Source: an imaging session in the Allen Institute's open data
# A few degrees of eye drift switch some visual cortex cells on and off

A neuron in this mouse's primary visual cortex was shown the same photograph every three-quarters of a second for a minute. Its response grew over several flashes, collapsed, and grew again. For a quarter of a minute it vanished altogether. The cell might have been tracking attention, or counting towards the next reward. In fact it was following the eye, which slid slowly sideways and jumped back each time the pattern restarted.

That mattered because so few cells were active. Of 85 excitatory cells, six carried the strong responses to the pictures the mouse had learned, and two of those six were switched on and off by the eye. The busiest cell of all was silenced by pictures and fired in the gaps between them, provided the mouse was running. The picture chose which few cells could respond, and the animal's own movements often decided whether they did.

## The circuit and the experiment

Excitatory cells in layer 2/3 of primary visual cortex combine input from layer 4, the thalamus and their neighbours, and send the result to higher visual areas. Each responds to particular patterns within a small region of the retinal image, its receptive field. Local inhibition keeps most of them quiet most of the time.

The cells here lay in one plane, 175 micrometres deep, in a four-month-old female mouse. They made the calcium indicator GCaMP6f and were imaged 31 times a second. Response sizes below are percentage increases in fluorescence. A "transient" is a rise clearly above noise, probably a short burst of spikes. Single spikes, and cells that never fired, will often have been missed. A few of the 85, including one of the six strong responders, may be dendrites or mixtures of cells.

The mouse was head-fixed on a running disc. For an hour, one of eight photographs flashed repeatedly for 250 ms, with 500 ms of grey between flashes. Licking when the picture changed earned water, and licking too early postponed the change. Occasionally a flash was omitted. Five minutes of grey screen came before and after the task, followed by ten showings of a 30-second film.

The mouse had seen these pictures in 23 earlier sessions. For the first 52 minutes she ran at about 30 cm/s, braking to lick, and caught 138 of 149 changes, typically in 345 ms. She also guessed, licking too early on two-thirds of trials and on 8 of 21 sham changes. Most response measurements come from this engaged period. All describe one session in one mouse.

## Eye position decides whether some cells respond

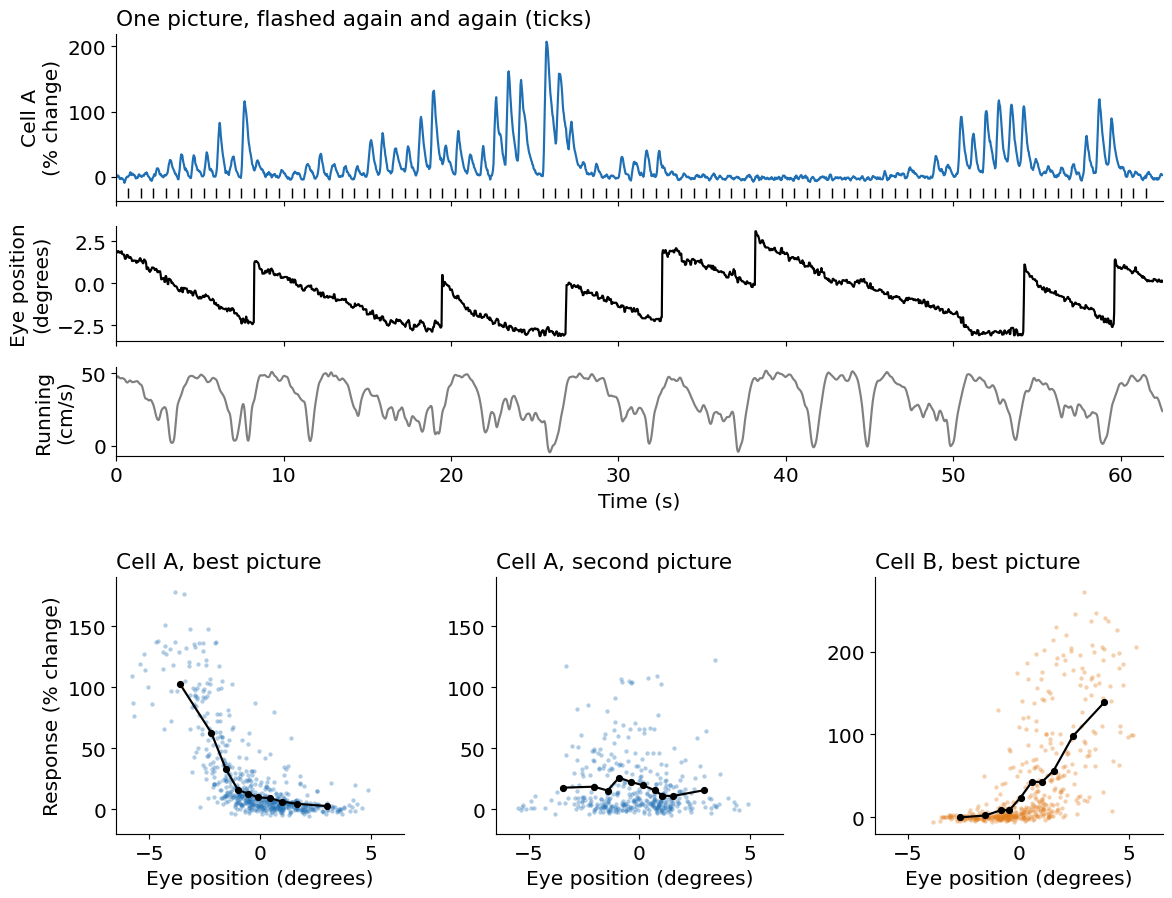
The eye moved in a sawtooth. It drifted horizontally at about a third of a degree per second and made eight quick jumps, or saccades, per minute. Of these, 84% went against the drift, typically by 4 degrees. On nine flashes out of ten the eye was within 3 degrees of its usual position. (Angles rest on a nominal calibration and are approximate.)

That small range was enough to take two cells from near silence to strong activity. Cell A responded to its best picture with an 82% rise when the eye was towards one end of the range and 4% towards the other, about 5 degrees away. Cell B did the reverse for its own best picture, going from 1% to 118%. One saccade could throw the switch. Between two flashes 1.5 seconds apart with a saccade between them, cell A fell on average from 47% to 10%, and cell B rose from 16% to 108%.

Eye position predicted 69% of cell A's flash-to-flash variance on held-out repeats, and 41% of cell B's. Running, pupil size, licking, brain movement and elapsed time together predicted almost none of A's variance. They predicted a fifth to a third for cell B, which also faded over the hour. The dependence on the eye held during fast running without licks, and in both halves of the engaged period. It was not universal: in the other four strongly responsive cells, eye position predicted 25%, 15%, 5% and 2%.

The likely mechanism is simply that the eye slides a feature of the photograph into or out of the receptive field. A shared change in excitability would move cells together, yet on the very same flashes cell A weakened while two others strengthened. A signal reporting eye position should affect all of a cell's responses alike, yet cell A's response to a second picture showed no such slope. The receptive fields were not mapped, so this remains an inference. A recent preprint reports that small eye movements explain much of the response variability in marmoset visual cortex (bioRxiv, PMC13738441).

The eye was also tied to the task. Of the resetting saccades, 81% came as the mouse accelerated, against 45% expected by chance. One followed 81% of rewarded changes as she set off again, about twice the chance rate. Saccades in head-fixed mice are known to accompany attempted head turns (Current Biology, 2020, PMC7284311), which may be the link. Through this route a visual cell can appear to signal a decision. Cell A responded about 40% more on flashes that drew a mistaken lick, but the difference disappeared at matched eye positions.

The mouse herself was untroubled. She caught 90–94% of changes whether the eye was at either end of its range or in the middle, and saccades did not provoke extra licks. Her judgement presumably draws on enough cells for these gains and losses to cancel.

## Eight cells dominate the task, but a film recruits many more

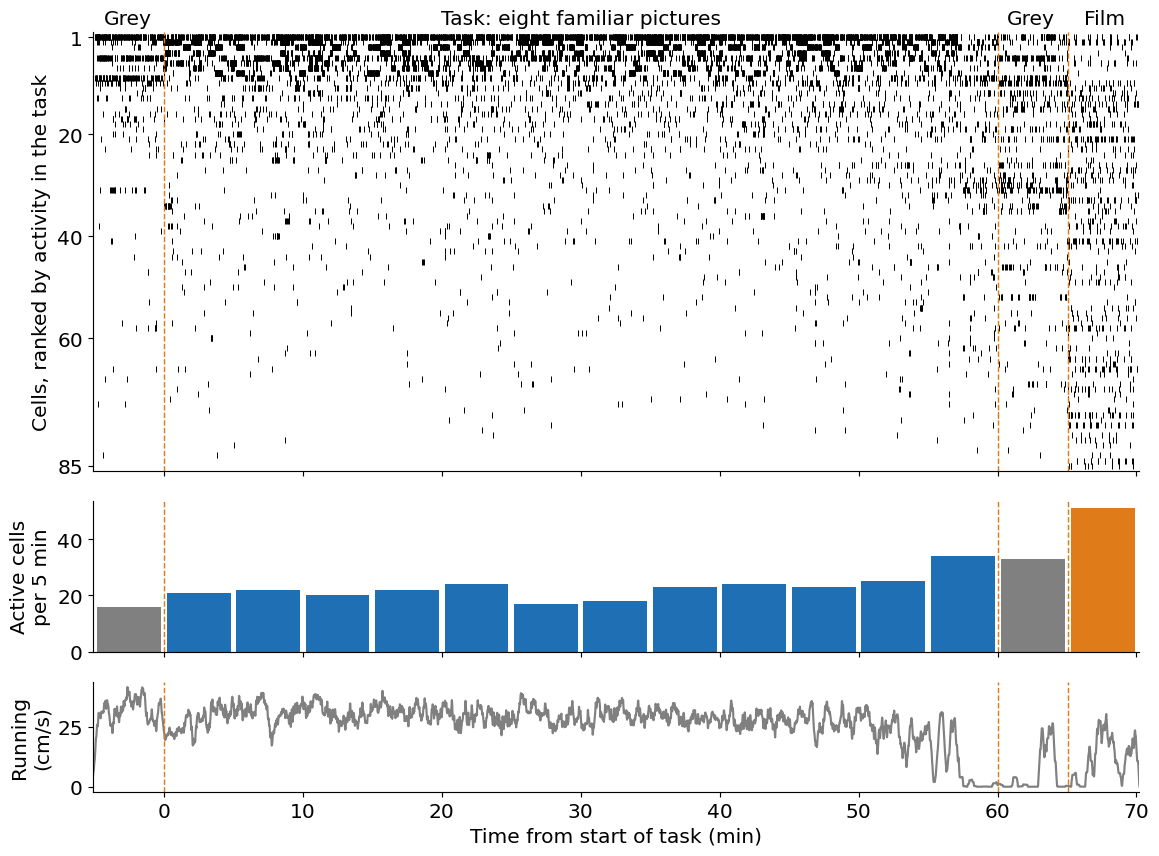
Eight cells produced 72% of the 9,369 transients in the task. The median cell produced 19 in the whole hour, and 64 of the 85 produced fewer than one a minute. An average flash and the gap after it drew transients from fewer than two cells.

Six of the busy eight, called picture cells here, each responded strongly to between one and three photographs. Their activity identified the picture on 63% of held-out flashes, where chance is 12.5%. The other 79 cells together managed 48%, and all 85 managed 71%. The quiet majority therefore held some information, although part of it may have leaked from the surrounding mesh of axons and dendrites, whose glow alone gave 57%. Other work has also found that a few highly responsive cells carry most of the information about a natural image (Nature Communications, 2020, PMC7018721).

Many of the quiet cells were perfectly able to respond. The film left the average rate almost unchanged, at 1.9 transients per cell per minute against 1.8, but spread it far more widely. The film's own busiest eight produced only 29% of its transients, and the task's busiest eight just 9%. In the film's five minutes, 51 cells produced at least five transients, compared with 17–25 in five-minute stretches of the task before the mouse stopped running.

Part of that spread came with rest, before the film began. On the preceding grey screen 33 cells were already active, and the busiest eight produced about half the transients. But the film recruited the quiet cells even during running, when they gave 1.4 transients a minute against 0.3 late in the task.

Twenty-four cells fired at the same moment of the film on at least half of its showings; shuffled timing yields fewer than one such cell. Seventeen of them had been among the quiet cells in the task, and a few had been almost silent for the entire hour. Four of the six picture cells, meanwhile, gave three transients or fewer in the whole film.

The probable explanation is narrow tuning with a high threshold. Eight still pictures rarely contain what a given cell needs, and a film offers many more patterns as well as motion. Familiar pictures are also known to recruit fewer excitatory cells than new ones in this task (eLife, 2020, PMC7043888). With no new pictures in this session, the contribution of learning cannot be measured.

## A brief picture sets off a sequence that outlasts it

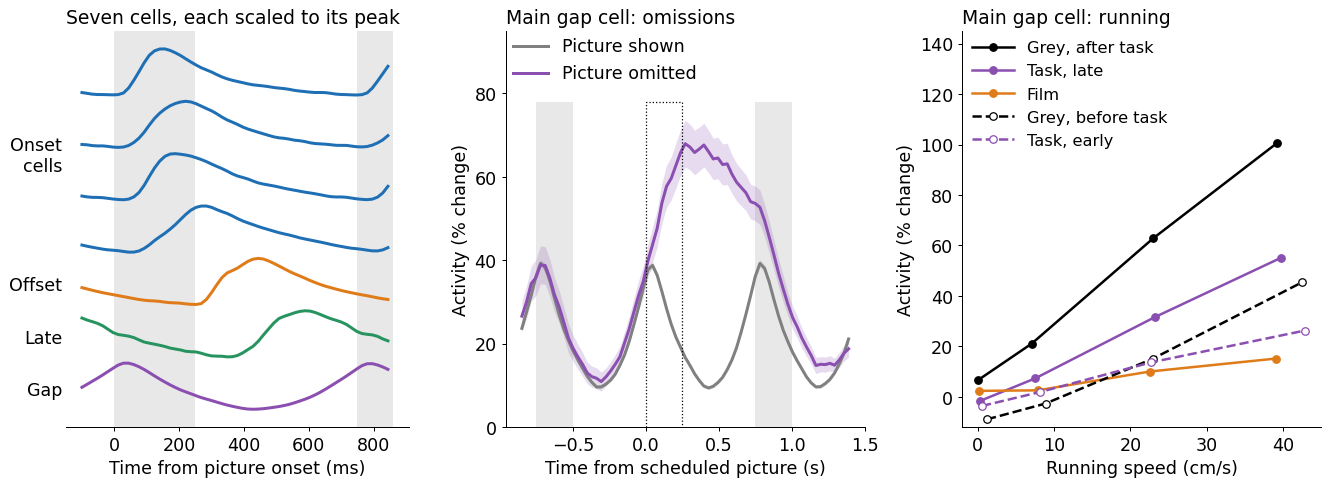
The picture cells responded at different times. Five had responses that reached half their peak between 75 and 180 ms after a preferred picture appeared. The sixth did so at 325 ms, which is 75 ms after the picture disappeared. This offset cell preferred the same two photographs as cell A, so one marked their arrival and the other their removal.

Two cells also gave responses at 430–465 ms, well into the grey interval. Timing was not a fixed property of the cell. One of the two answered one photograph at 105 ms and two others at 440 and 465 ms. The other responded twice to a single flash of one photograph, once early and once late. Most of these average timings were precise to about 10 ms, although absolute values could be off by an imaging frame of 32 ms.

A plausible mechanism is that a picture excites a cell when its light and dark regions match the receptive field, and suppresses it when they are reversed. The return to grey then acts as a stimulus, or releases a rebound. Because flash duration never varied, a response to offset cannot be strictly separated from a long fixed delay. Either way, the blank screen was not blank in the cortex: cells were still reporting which picture had just gone.

## The busiest cell fires when there is no picture

One cell produced 21% of all transients in the task. Every picture shut it down. Its fluorescence reached a minimum about 420 ms after picture onset, then climbed until the next flash cut it off. When that flash was omitted the climb continued for about another 300 ms, and activity averaged 61% above baseline against 22% after an ordinary flash. Four other cells rose during omissions by a smaller 3–11 percentage points. The picture cells gave no response to a missing picture.

This gap cell depended on running. In the task it produced 39 transients a minute while the mouse ran and 2 while she stood still. On 25 omissions when she was stationary, its activity stayed at 1%. On a plain grey screen its average activity rose with speed, whereas the film, which has no gaps, held it down even during fast running.

Its omission response could be mistaken for a prediction error, but a simpler account fits: running excites the cell, visual patterns inhibit it, and an omission lets it recover for longer. The rise began before the flash was due and reached roughly the level seen on a plain grey screen. Both grew over the session. During running, omissions gave 46% early in the task and 86% late, against 30% on grey just before the task and 78% just after. A rebound probably contributes too, because the cell climbed twice as high after some pictures as after others. Not all gap cells needed running, since the third strongest responded to omissions equally well at rest.

Electrical recordings in this task likewise show firing that ramps through an omission without a break (Science Advances, 2025, PMC12094227). Such ramps are typical of the inhibitory cells that express the peptide VIP and rare among excitatory cells (eLife, 2020, PMC7043888). VIP cells mainly suppress other inhibitory cells, so one guess is that they lift inhibition from this cell, or that it shares their input. Its excitatory identity rests on the genetic label alone.

## Cells respond most when their picture has been away, and so does the mouse

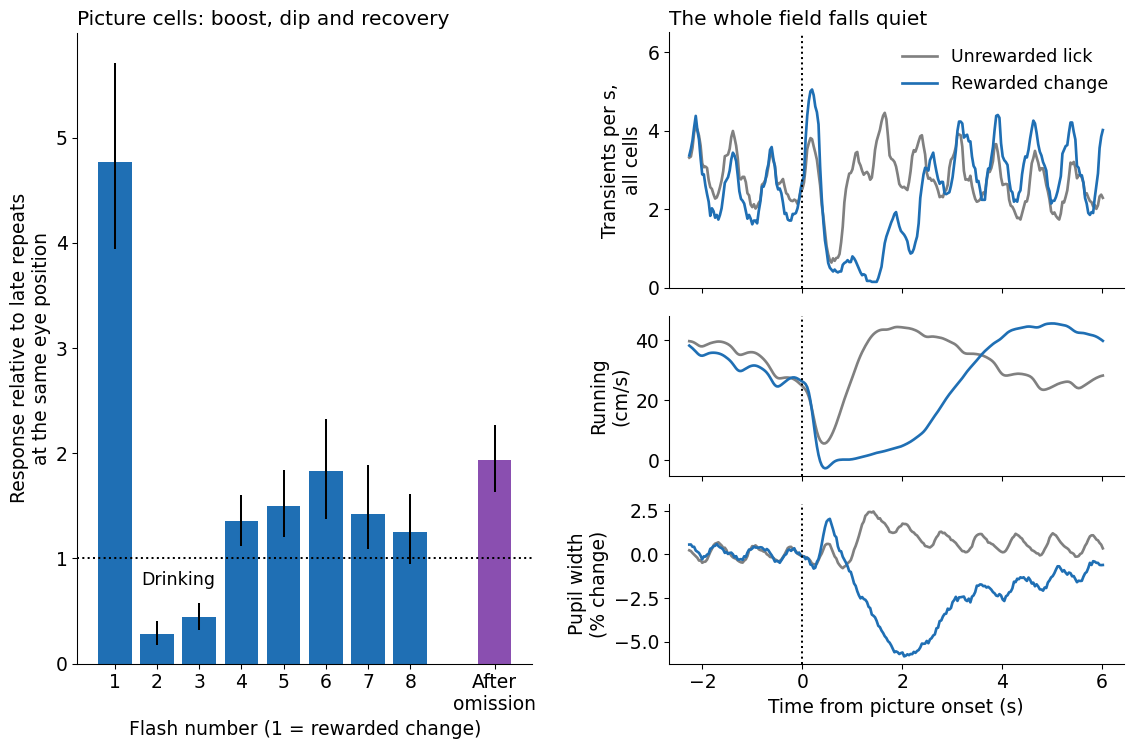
The five cells with onset responses answered a newly changed picture 4.8 times as strongly as a late repeat at the same eye position (95% interval 4.0–5.7). Each showed the boost, ranging from 2-fold to 14-fold, whereas the offset cell responded less to a change than to a repeat. An omission, which merely lengthened the grey interval from 0.5 to 1.25 seconds, raised the next onset response 1.9-fold, with four of the five cells contributing.

Licking followed the same order. The mouse began licking on 11% of ordinary repeats, 50% of flashes after an omission and 93% of changes. She licked during only 2% of the omissions themselves. She treated a picture returning after a slightly longer pause as though it might be new.

This is what would happen if repetition weakened the synapses carrying a picture, a pause restored them, and a later stage triggered licking on any unusually large response. A model with depressing synapses reproduces the same error in other mice (PLoS Computational Biology, 2021, PMC8480767).

These particular cells did not explain her other mistakes. On ordinary repeats their pooled response was the same whether or not she licked (0.99 and 1.02 times the expected size). The offset cell, which fires just as she brakes, was more than halved on those licks. Such errors probably came from timed guessing, since mistaken licks rose from 2% of flashes about two seconds after the start of an unrewarded bout to 27% at about four seconds.

## The circuit falls quiet while the mouse drinks

Between 0.5 and 2 seconds after a rewarded change, activity across the field fell by 72%, from 2.6 to 0.7 transients a second. It fell on 93% of 143 occasions. The three strongest gap cells lost 99% of their activity, the picture cells about half, and the remaining cells about three-quarters. The mouse stood almost still and her pupil narrowed by nearly 6%.

The onset responses therefore did not decline smoothly with repetition. The second and third flashes evoked only about 0.3 and 0.4 of a late repeat's response. The fourth to seventh, arriving as she finished drinking and ran again, evoked 1.4 to 1.8 times that response. Adaptation that simply builds up with each flash cannot produce such a recovery. Eye position was matched, the eye stayed open, and the typical cell's raw brightness changed by only 0.5%, which argues against cells moving out of focus.

The quiet lasted roughly as long as the stop. Unrewarded licks brought a brief halt and a brief dip. On 18 missed changes through which she kept running, activity fell only from 2.7 to 2.3 transients a second. The likeliest cause is withdrawal of the excitation that accompanies running, on top of adaptation left by the large first response.

Drinking may add suppression of its own, since standing still late in the task left 1.8 transients a second. But picture responses were also weak after missed changes, most of which occurred at rest. This session cannot separate reward from stopping.

## When the mouse stops working, other cells take over

Engagement ended in two steps. The pupil had widened by 17% over the first 52 minutes. In the next five it grew wider still, to 28% above its starting size, while the mouse ran in bursts and caught only 12 of 23 changes. Five of the eleven misses came during pauses. Then she stopped, the pupil shrank by about a quarter, and she missed all 17 remaining changes. Performance thus first failed while the pupil was at its widest in the task.

The picture cells, which had averaged 12 transients a minute and slipped to 9 in the last minutes of running, fell to 5 at rest. The main gap cell nearly stopped. Ten previously quiet cells became active, rising from 0.3 to 2.6 a minute. Their preference held up in a separate test on the grey screen afterwards, with 4.3 transients a minute at rest and 1.1 during running, although that comparison includes only 50 seconds of running. It disappeared during the film.

A small pupil was not enough to release these cells. They were quiet before the task, when the pupil was just as small but the mouse was running. Nor was a brief stop enough, for they stayed nearly silent while she drank. A reasonable guess is that the active, running state recruits inhibition that holds down one set of excitatory cells while another set gains drive. Running is known to activate several classes of inhibitory cell in this cortex, in ways that depend on what is on the screen (eLife, 2016, PMC5030095).

## What remains open

Sustained rest and the film came only at the end of the session, so they are entangled with satiety, fatigue and slow movement of the tissue. Over the task the field slid sideways by about a cell's width, and a third of the cells changed in resting brightness by more than a tenth. The main gap cell brightened by a quarter, so part of its growth may be a change of focus.

Other slow changes lack an explanation. Cell B's response fell about fivefold after the first half hour even at favourable eye positions, while its resting brightness barely changed. Cell A's response to its best picture was stable, yet its response to its second picture also fell fivefold. Loss of focus cannot weaken one picture and spare another. Habituation and a vertical shift of gaze, which amounted to about a third of a degree, remain candidates.

The firmest result concerns cells A and B. Much of their apparent noise was an orderly dependence on where the eye pointed, most likely because a picture that stayed fixed on the screen kept moving on the retina.

